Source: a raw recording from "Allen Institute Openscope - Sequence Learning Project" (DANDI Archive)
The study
Head-fixed mice on a running wheel passively view three 2 s natural movie clips (A, B, C) while two-photon microscopy images four visual cortical areas, two depths each. Random-order sessions come before and after training on a fixed A-B-C sequence. It asks whether cortical neurons come to predict a learned sequence, and whether this is common to several areas.

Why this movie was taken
One excerpt of many, not chosen for its content; a random-order session with three earlier training sessions on record. Awake male mouse 695164, 144 days, Cux2-CreERT2;Camk2a-tTA;Ai93(TITL-GCaMP6f); posteromedial visual cortex (PM), 159 µm deep, 30 min into the session. GCaMP6f in upper-layer excitatory neurons brightens when a cell fires. Left: fluorescence. Right: dF/F against each pixel's clip median, 0 (black) to +28% (white), extra smoothing; flickering speckle is noise. 142 frames, about 0.42 s apart, each averaging 4 raw frames, so fast events blur; 1.21 µm pixels. Motion-corrected by the authors; no bleaching correction stated. Onsets (s), 2 s each: A -1.2, 8.8, 12.8, 14.8, 16.8, 20.8, 26.8, 32.8, 42.8, 44.8, 50.8; B 2.8, 22.8, 30.8, 40.8, 46.8, 54.8, 56.8; C 18.8, 24.8, 28.8, 34.8, 36.8, 38.8, 48.8, 58.8; grey 0.8, 4.8, 6.8, 10.8, 52.8. Running: 3 s means of 0-4 cm/s before 21 s, then 0.

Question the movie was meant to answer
Which cells, if any, change fluorescence, when, and is there any consistent relation to clip identity, grey screen or running?

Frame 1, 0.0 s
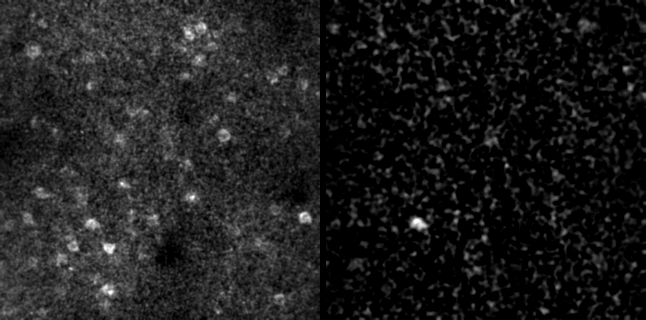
This is a sheet of layer 2/3 in PM, a higher visual area that in mice receives strong input from primary visual cortex. Its Cux2-lineage excitatory neurons carry GCaMP6f: spikes open voltage-gated calcium channels, calcium enters, and the indicator brightens within tens to hundreds of milliseconds, then fades as calcium is pumped out. Several somata appear as rings because GCaMP6f fills the cytoplasm and is largely kept out of the nucleus. The haze between them is probably neuropil, the dendrites and axons of many cells, and the dark patches are probably blood vessels that absorb or block light.

The experiment asks whether these cells follow clip identity, grey screen, running or learned order; here the clips come in random order, so an A cannot reliably predict a B.

About 1.2 s into clip A, the population is mostly quiet. One neuron among the lower-left group of somata stands well above its own median in dF/F, so it has probably just fired a burst. Other somata that are bright in raw fluorescence, including its close neighbours, show no comparable rise; their brightness therefore reflects indicator level or resting calcium rather than a current response. One event cannot yet tie this cell to clip A, as spontaneous firing or running could also explain it.

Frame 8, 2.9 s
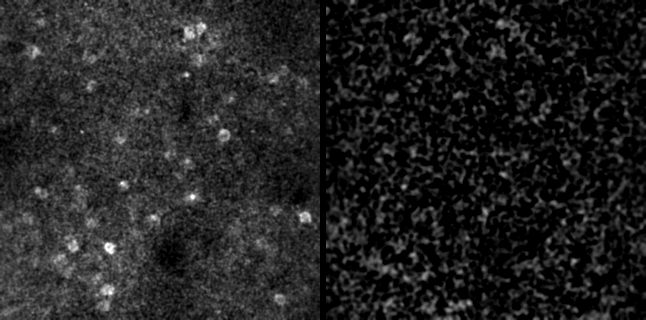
Firing here is sparse and passes from one site to another rather than recruiting the population together. The lower-left neuron dims by 0.4 s and is back near baseline by 0.8 s, as expected when GCaMP6f calcium clears after a brief burst; this supports the earlier reading. A cell at the right edge flashes at 0.4 s, late in clip A, and has largely faded by 0.8 s. Two small spots at the left edge brighten at 0.8 s, as A gives way to grey, and are gone by 1.7 s. They may be parts of one cell or of its processes, although brain movement at the edge is possible.

A slower event follows in grey: a patch beside the upper soma cluster builds from 1.7 to 2.5 s and almost vanishes by 2.9 s. No sharp ring underlies it, so it is probably an out-of-focus neuron or local neuropil. It could be an off response, or spontaneous. Clip B began only about 0.1 s ago, too early to judge.

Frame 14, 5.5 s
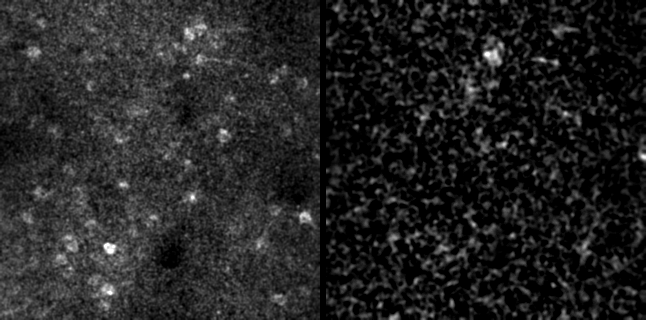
One neuron in the lower-left group probably fires soon after clip B begins: its soma brightens in raw fluorescence and dF/F at 3.4 s, about 0.6 s into B, fades at 3.8 s and is near baseline by 4.2 s. The single response cannot separate tuning to B from spontaneous firing, and most other cells show no clear rise during the clip.

After grey returns at 4.8 s, the patch beside the upper soma cluster lights up again. It was silent throughout B, is still near baseline at 5.0 s, and reaches about 20% above its surroundings by 5.5 s, 0.7 s into grey. It occupies the same place as at 1.7–2.5 s, which began 0.9 s into the previous grey, so a response to the screen going grey is now a serious possibility. A faint streak below it, also seen at 2.1 s, lights up at the same time and may be one of the cell's dendrites. The plane probably moves slightly in depth here, perhaps with the slow running, and could help reveal thin processes and the flash at the right edge. It does not explain why the same soma-sized patch returns at the same delay.

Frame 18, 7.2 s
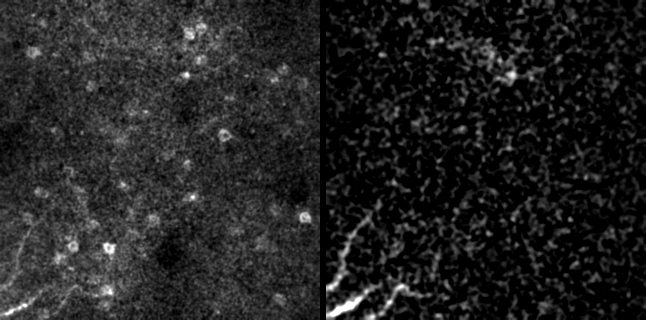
The most striking activity so far arises in grey, with no clip driving it. By 7.2 s, several branching processes light up together and converge on the lower-left corner. They are probably dendrites of one neuron whose soma lies outside this plane or field, filled with calcium by a burst, perhaps with spikes spreading back into the tree. Faint traces appear at 6.7 s, so the rise takes about one frame. Nearby somata stay in place with clear rings, which favours calcium entry over a lateral shift, though a small focus change could still help reveal the branches.

Before this, one soma in the lower-left group flashes at 6.3 s, dims by 6.7 s and is near baseline by 7.2 s, probably a brief burst. The patch by the upper cluster stays lit to 6.7 s, then falls to a weak residue at 7.2 s even though a second grey period began at 6.8 s. Its firing therefore looks more like a response of about a second that follows the change to grey than one sustained by the grey screen. The compact cell below the upper cluster brightens as the patch fades.

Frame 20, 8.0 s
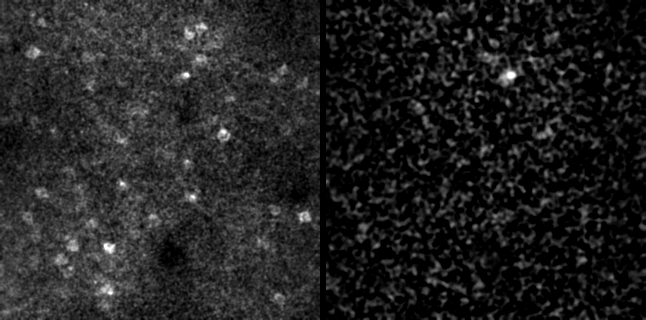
The dendritic event ends abruptly: by 7.6 s every branch in the lower-left corner has gone from both raw fluorescence and dF/F, and none returns by 8.0 s. Thin dendrites can clear calcium quickly because of their high surface-to-volume ratio, and GCaMP6f decays fast enough for most of a brief signal to fade in one frame. The somata elsewhere keep their contrast and positions from 7.2 to 8.0 s, so a change of plane is a poor explanation for the loss; the branches most likely dimmed because their calcium fell.

Activity continues at one compact cell just below the upper soma cluster. It stays raised at 7.6 s, while the diffuse signal around it fades, then brightens further by 8.0 s, probably through renewed firing. All this falls within grey, so no clip is driving it directly, but spontaneous firing or running remain possible causes.

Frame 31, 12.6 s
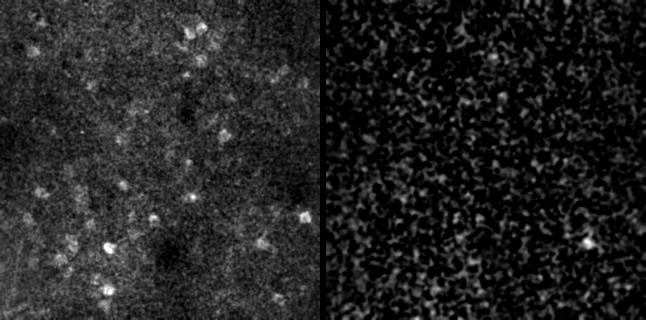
Clip A (8.8–10.8 s) comes with three bursts. At 9.3 s, 0.5 s into the clip, the bright soma at the bottom of the lower-left group saturates dF/F and falls most of the way back by 9.7 s. At 10.5 s, 1.7 s into A, the right-hand member of the upper pair and the compact cell below it rise together, each by about 22%. Both therefore start before the screen goes grey at 10.8 s. The upper soma stays high at 10.9 s while the compact cell has halved, and both are near baseline by 11.8 s. The upper cell's neighbour never rises, which favours bursts over movement.

The compact cell also fired in grey at 7–8 s, so it is not specific to A. The lower-left neuron that was active 1.2 s into the first A shows no matching rise here; layer 2/3 cells often skip trials.

In the grey that follows, the patch beside the upper cluster reaches only 8–9%, far weaker than in the earlier greys. At 12.6 s, late in grey, a soma in the lower right brightens on its own.

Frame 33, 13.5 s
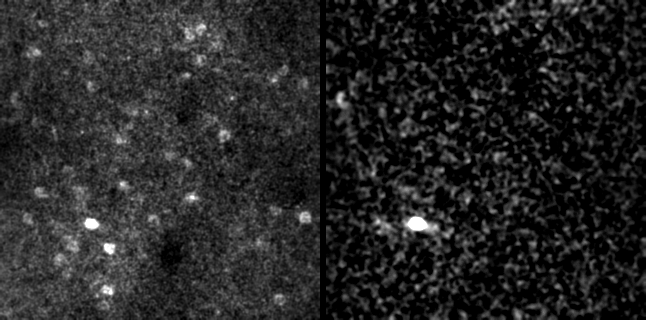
One neuron in the lower-left group fires what is probably a strong burst early in clip A. Its soma is dim at 13.0 s, 0.2 s after onset, but by 13.5 s it is among the brightest cells in the raw image, about 50% above its surroundings, and saturates the dF/F scale. Fast calcium entry with many spikes would give this one-frame jump. Its neighbours keep their places and brightness, which argues against movement. The weaker signal flanking the soma may be its proximal dendrites or out-of-focus light. This is the same neuron that was bright at 0.0 s, 1.2 s into an earlier A, so both of its bursts fall in A; yet it was silent through the A at 8.8 s.

Firing is again one cell at a time. The lower-right soma is back near baseline by 13.0 s, when the soma at the bottom of the lower-left group rises by about 15%. It also fired at 9.3 s, so it has now responded 0.5 and then 0.2 s into two successive As, a first hint of locking to the clip. A faint cell at the left edge brightens at 13.5 s.

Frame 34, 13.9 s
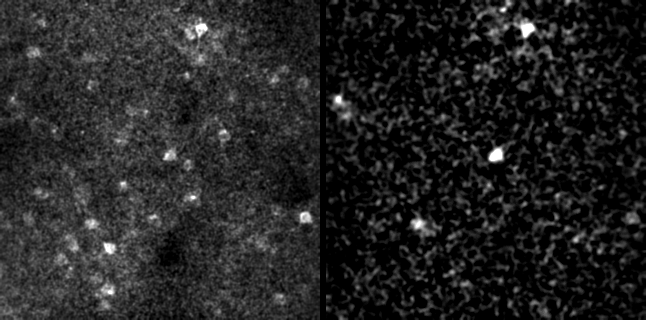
Firing passes to new cells as clip A runs, rather than being sustained in the first responder. By 13.9 s, 1.1 s into the clip, a soma near the centre of the field and the right-hand member of the upper pair both jump within one frame and saturate dF/F. The other upper soma stays low, as do most cells, so these are probably separate bursts and not a focus shift. The left-edge cell also remains active, with a brighter, more compact spot.

The lower-left neuron has meanwhile dropped from saturation to a modest residue. Its strong firing has therefore probably stopped, and calcium is being cleared.

Successive movie features could drive different cells in turn, but spontaneous firing or running could also scatter bursts like this. The previous A evoked no clear rise at 0.9 or 1.3 s. The same upper-pair soma did fire in that A, but from 1.7 s after onset, so it has burst in two As in a row without keeping the same timing.

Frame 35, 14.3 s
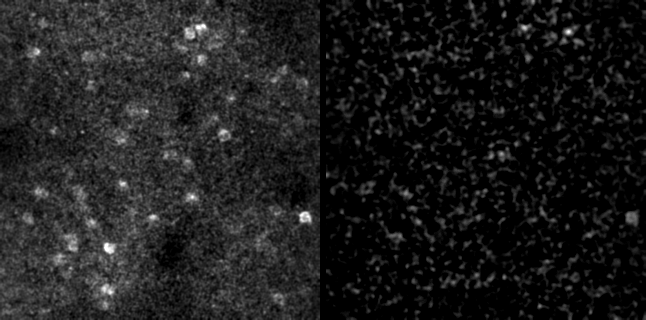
The bursts end together: 1.5 s into clip A, none of the neurons active at 13.9 s is still strongly raised. The central soma falls from saturation to a faint residue in one frame, the left-edge cell disappears into the noise, and the lower-left neuron finishes its decline. The active upper-pair soma keeps a small residue. Firing has probably stopped in each, letting calcium be pumped out, and GCaMP6f is fast enough to lose most of a brief signal in about 0.4 s. The inactive somata keep their contrast and places across the drop, so a change of focus is not needed to explain it.

Only the right-edge soma stays weakly raised, and a small spot beside the upper pair is barely above noise. Since A is still playing, its presence alone does not sustain firing here; any drive would have to come from particular moments in it.

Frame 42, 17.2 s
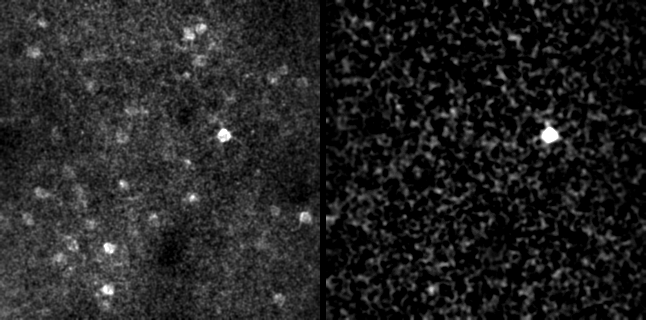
The repeated clip A now shows two sites that keep coming back at about the same moment. The soma at the bottom of the lower-left group saturates dF/F at 15.1 s, 0.3 s into A, and rises again more weakly at 17.2 s, 0.4 s into the next A. It also fired at 9.3 and 13.0 s, so it has risen 0.2–0.5 s into four consecutive As, by roughly 24, 15, 22 and 10%, and stayed low in the one B. The left-edge spots brighten at 15.6–16.0 s, 0.8–1.2 s into A, with one lingering to 16.4 s; the left-edge cell was active at 13.5–13.9 s, 0.7–1.1 s into the A before. Timed responses to movie content are the simplest reading, though only one B and no C has been seen.

Other cells do not repeat: the central and upper-pair somata active at 1.1 s in the earlier A are silent at 1.2 s in this one. A soma near the lower-right corner, not the one seen at 12.6 s, rises weakly late in A at 14.7 s. A soma right of centre saturates only at 17.2 s, probably a strong burst; the steady neighbours argue against movement.

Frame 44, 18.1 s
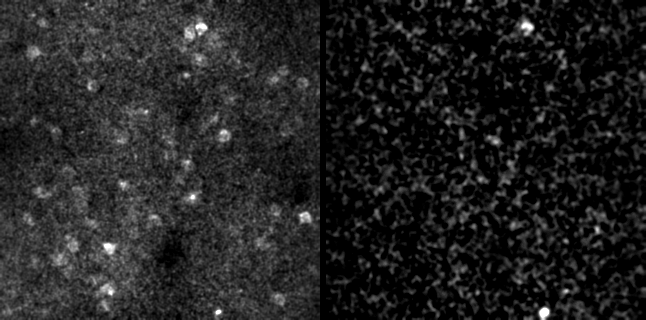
Clip A again recruits different neurons in turn. The soma right of centre falls from saturation to near baseline within one frame, so its burst was brief, and the weak rise at the bottom of the lower-left group also ends. At 17.7 s, 0.9 s into A, the right-hand member of the upper pair saturates dF/F while its neighbour stays low. A thin process lights up with it, running from the soma toward the cell below; this is probably a proximal dendrite filled with calcium by back-propagating spikes. By 18.1 s that process is lost and the soma is fading.

A compact cell at the bottom edge, unseen at 17.2 s, also saturates at 17.7 s and stays equally bright at 18.1 s, so it probably kept firing.

The upper-pair soma has now burst in three of the last four As, but starting 1.7, 1.1 and 0.9 s after onset. That spread is wider than expected for a response to one moment of the movie, and the As are so close together that a cell in an active spell would also hit several of them.

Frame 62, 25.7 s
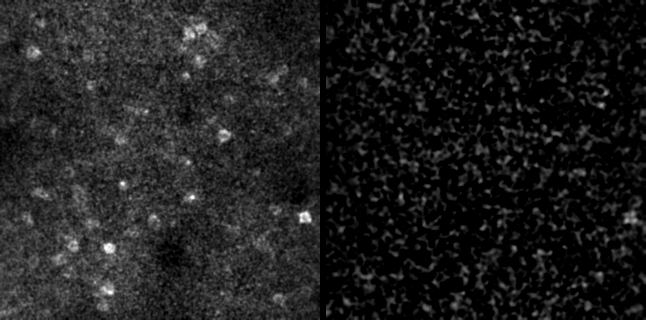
The sheet falls nearly silent as the movie moves beyond A, giving the first look at C and a second look at B. The upper-pair soma is near baseline by 18.9 s; the bottom-edge cell and the soma right of centre keep weak signals there, as C begins, and are down by 19.4 s. No soma rises clearly through the rest of this C or through B.

The one clear burst falls in A: at 21.9 s, 1.1 s after onset, a soma in the lower-left group brightens for a single frame while its neighbours hold steady. It lies just beside the bottom soma that fired early in four As. That bottom soma stays at baseline 0.2–1.0 s into this A, and the left-edge, upper-pair and central sites are silent too, so every candidate response to A can fail on a given trial.

At 25.7 s, 0.9 s into the second C, the right-edge soma rises weakly, probably through modest firing. Running stopped at about 21 s, but the quiet had already begun by 19.4 s, so stopping did not start it.

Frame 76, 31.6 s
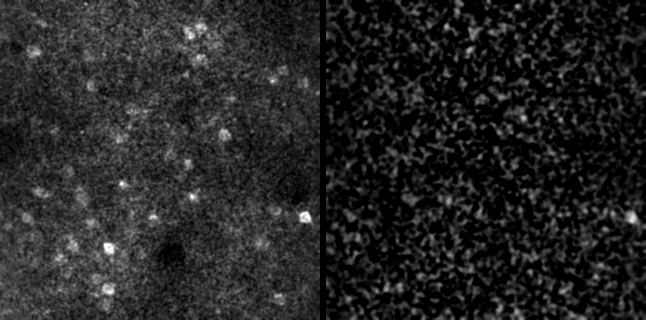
Two sites fire again at their usual moments in clip A, now with the mouse still. At 27.3 s, 0.5 s into A, the soma at the bottom of the lower-left group saturates dF/F for one frame. It has now risen 0.2–0.5 s into five of the six As seen from their start, and in none of the Bs or Cs so far. At 27.8 s, 1.0 s in, the pair of spots at the left edge saturates, then is gone by 28.6 s; the same site was lit 0.7–1.1 and 0.8–1.6 s into two earlier As. Early and middle moments of A therefore probably drive different neurons, unreliably, and running is not required.

The right-hand member of the upper pair rises more modestly at 26.1 s, 1.3 s into C. Having burst in three As, it is not selective for A. In the next C, only a soma low on the right rises weakly at 29.0 s.

The right-edge soma then rises at 31.6 s, 0.8 s into B, probably by firing. It was also weakly raised in A and C, so it shows no clip preference.

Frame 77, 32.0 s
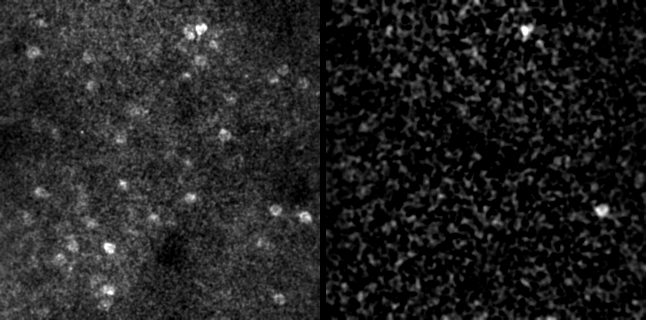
Two neurons fire about 1.2 s into clip B, showing that the recent quiet was not a general loss of responsiveness. The right-hand member of the upper pair and a soma just inward of the right-edge cell both jump in dF/F within one frame, each about 20% above its surroundings, and both brighten in raw fluorescence. The right-edge soma meanwhile returns to near baseline, so its firing has probably stopped. Inactive somata barely change, which favours two separate bursts over a depth shift.

The upper-pair cell burst in three earlier As and rose in C at 26.1 s, so with this event it has fired in all three clips and cannot be selective for one. It was silent at similar times in both earlier Bs, so locking to B is unsupported too. Both cells fire while the mouse is still, so neither burst needs running; shared visual drive or chance could explain their coincidence.

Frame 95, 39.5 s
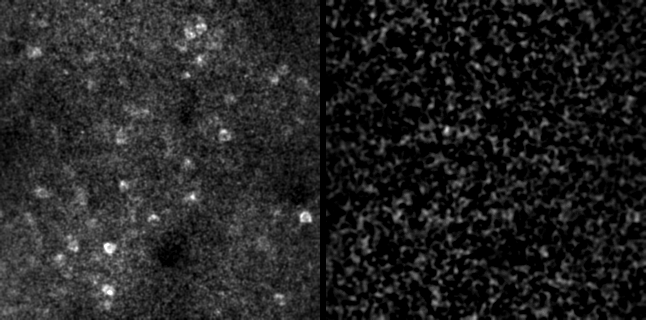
Clip A brings the strongest burst of this stretch, from the right-edge soma. At 33.7 s, 0.9 s into A, it saturates dF/F, about 33% above its surroundings, and stays there at 34.1 s with a process beside it lit, probably a dendrite. At 34.5 s it still holds half that signal and is near baseline soon after. It had risen in B at 31.6 s, so the burst is not a sign of tuning to A. The two neurons that fired in B were already quiet by 33.2 s. The compact cell below the upper cluster fires at 34.1–34.5 s, 1.3–1.7 s into A; it also rose 1.7 s into the A at 8.8 s, but fired in grey at 7–8 s.

The bottom lower-left soma and the left-edge spots both stay silent in this A.

Three Cs follow. At 35.3 s, 0.5 s into the first, a soma in the upper left jumps by 28% for one frame, the first clear burst of a new cell in C; it does not repeat in the next two. Otherwise only weak rises appear, including a small spot below the soma right of centre at 39.1 s, early in the third C.

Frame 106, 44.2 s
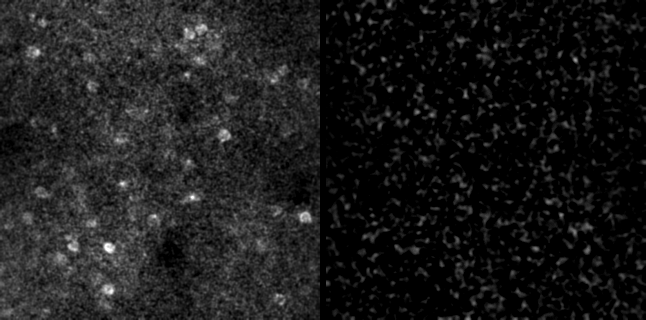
The sheet stays essentially silent through the end of C, all of B and most of A, with no soma making a convincing jump. The weak rise left of centre at 39.5 s has gone by 40.4 s, so it was at most a few spikes and may have been noise. A faint streak near the centre at 41.2 s and a diffuse glow nearby at 41.6 s are no stronger evidence of firing. Silence here means no strong bursts rather than no spikes: in simultaneous electrical and calcium recordings from lines like this, fewer than 10% of isolated single spikes were detectable on average [PMC8060029].

This B offers a useful test. The upper-pair cell and the one just inward of the right edge stay at baseline throughout, although both fired 1.2 s into the previous B. That favours chance or unreliable responses over firm locking to B. The A that follows tests the other candidates: the bottom lower-left soma stays flat in its early window and the left-edge spots in theirs, so both have now lapsed for two As running. The mouse has been still since 21 s, and both fired at about 27–28 s in the same still state, so stillness alone does not explain the lapse.

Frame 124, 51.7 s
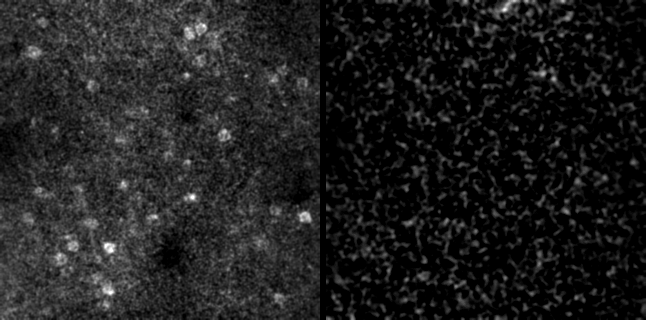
A neuron beside the upper pair bursts at the start of C. Its soma begins to rise at 48.8 s, as C replaces B, and saturates dF/F at 49.2 s, 0.4 s into the clip, while the adjacent pair stays low, which argues against movement. Faint spots trailing below it may be one of its dendrites. It is almost back to baseline by 49.6 s. Early C or the B-to-C switch could have driven it, but it was silent in every earlier C, so spontaneous firing remains possible. With it, a small spot under the soma right of centre rises at 48.8–49.2 s; the same spot rose 0.3 s into the C at 38.8 s, a weak hint of a response to early C.

Elsewhere activity is weak: a left-side soma rises slightly at 46.7 s, late in A, and one in the upper left at 48.0 s in B. The upper-pair cell and the one inward of the right edge are silent throughout B, further weakening locking to B. The bottom lower-left soma is silent in both As here, and the left-edge spots through the first and so far into the second. At 51.7 s, 0.9 s into A, a short streak brightens at the top edge, probably a dendrite.

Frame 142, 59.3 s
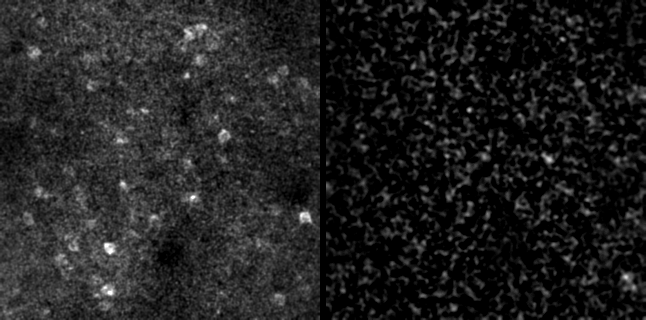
Grey again brings its own activity, with the mouse still. The patch beside the upper cluster, silent through more than 35 s of unbroken clips, lights at 53.4 s, 0.6 s after the screen goes grey, reaches 24% at 54.7 s and fades within 0.7 s of B starting. It has now responded strongly to three changes from clip to grey and weakly to one, and clearly in no clip beyond that brief tail, the most consistent relation to the screen here. A soma below and inward of the right-edge cell starts rising at 53.9 s and peaks at 54.3 s, over 50% above its surroundings. Branches radiating from it light up too, probably dendrites filled with calcium by spikes spreading back into them. The same soma rose late in grey at 12.6 s, so both its bursts fall in grey. A weak residue remains at 55.5 s.

Just before, at 52.6 s and 1.8 s into A, the compact cell below the upper cluster fires, as it did late in two earlier As.

At 56.8 s a kinked process lights at the top edge, overlapping the 51.7 s streak, so a dendrite there is active in both A and B. The small spot under the soma right of centre rises again at 58.9–59.3 s, its third early-C rise. No soma responds consistently to B.

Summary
Layer 2/3 excitatory neurons in PM convert spikes into calcium entry, which GCaMP6f reports as a brief brightening. Throughout this minute the sheet fired sparsely. Isolated somata rose within about one frame and usually faded within one to three, while most neighbours stayed dim. Activity was richest in grey and in the closely spaced As before 18 s. After that, bursts were fewer: a bottom lower-left soma (27.3 s) and a left-edge site (27.8 s) in A, two cells in B (32.0 s), the right-edge soma in A (33.7–34.1 s), new cells in C (35.3, 49.2 s) and a strongly active neuron in grey (54.3 s). From 39 to 48 s there was no clear burst. No population-wide response to clip onset or offset appeared.

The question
The movie answers partly, and a few sites do follow the screen. A soma-sized patch beside the upper cluster rose 0.6–0.9 s after three of the four changes from clip to grey (0.8, 4.8, 52.8 s), weakly after the other, and rose in no clip beyond a brief tail into B. No other site followed any condition as strongly, and shuffling the clip order almost never gave so large an effect. The bottom lower-left soma rose 0.2–0.5 s into five of ten As (9.3, 13.0, 15.1, 17.2, 27.3 s) and in no B or C. A left-edge site rose about 1 s into three As. Chosen from many sites, these A responses would be weak evidence from this minute alone. But in a recording of the same field a day earlier, in fixed A-B-C order, the bottom soma fired at the same moment in seven of ten As and in no B or C. A small spot right of centre rose early in three of eight Cs here and six of ten then. No cell followed B consistently; the right-hand upper-pair cell fired in A, B and C. Bursts continued after running stopped, so running is not required; a modulatory effect cannot be judged. One random-order excerpt cannot test sequence prediction.

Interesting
1. A site that fires to grey. The patch begins well after the change and fades after about two seconds even when grey continues (6.8 s). A delayed offset response or release from suppression by the movies could explain it. Confidence in the link is fairly high, in the mechanism low. Another soma also burst only in grey (12.6, 54.3 s). Compare grey after each clip, and long grey, at a plane that contains the patch's soma.

2. An early-A neuron that lapses. After 27.3 s the bottom soma missed four As in a row. The mouse was already still by 27.3 s, and on the day before, also still, it fired often, so lack of running is not enough. In mouse V1, movie responses are brief episodes with stable timing and variable strength [PMC8397750]; PM may behave alike. Align all trials and compare pupil size and preceding clip. Because it fires to A in random order, prediction from C is not needed.

3. Branches lighting with cells. Processes lit beside the upper-pair soma (17.7 s), the right-edge soma (33.7–34.1 s) and the grey neuron (54.3 s), and without a visible soma at 7.2 s. Back-propagating spikes are likely; at 7.2 s a small focus change may have helped reveal them. Fast imaging of soma and dendrite with a calcium-insensitive red marker would decide.

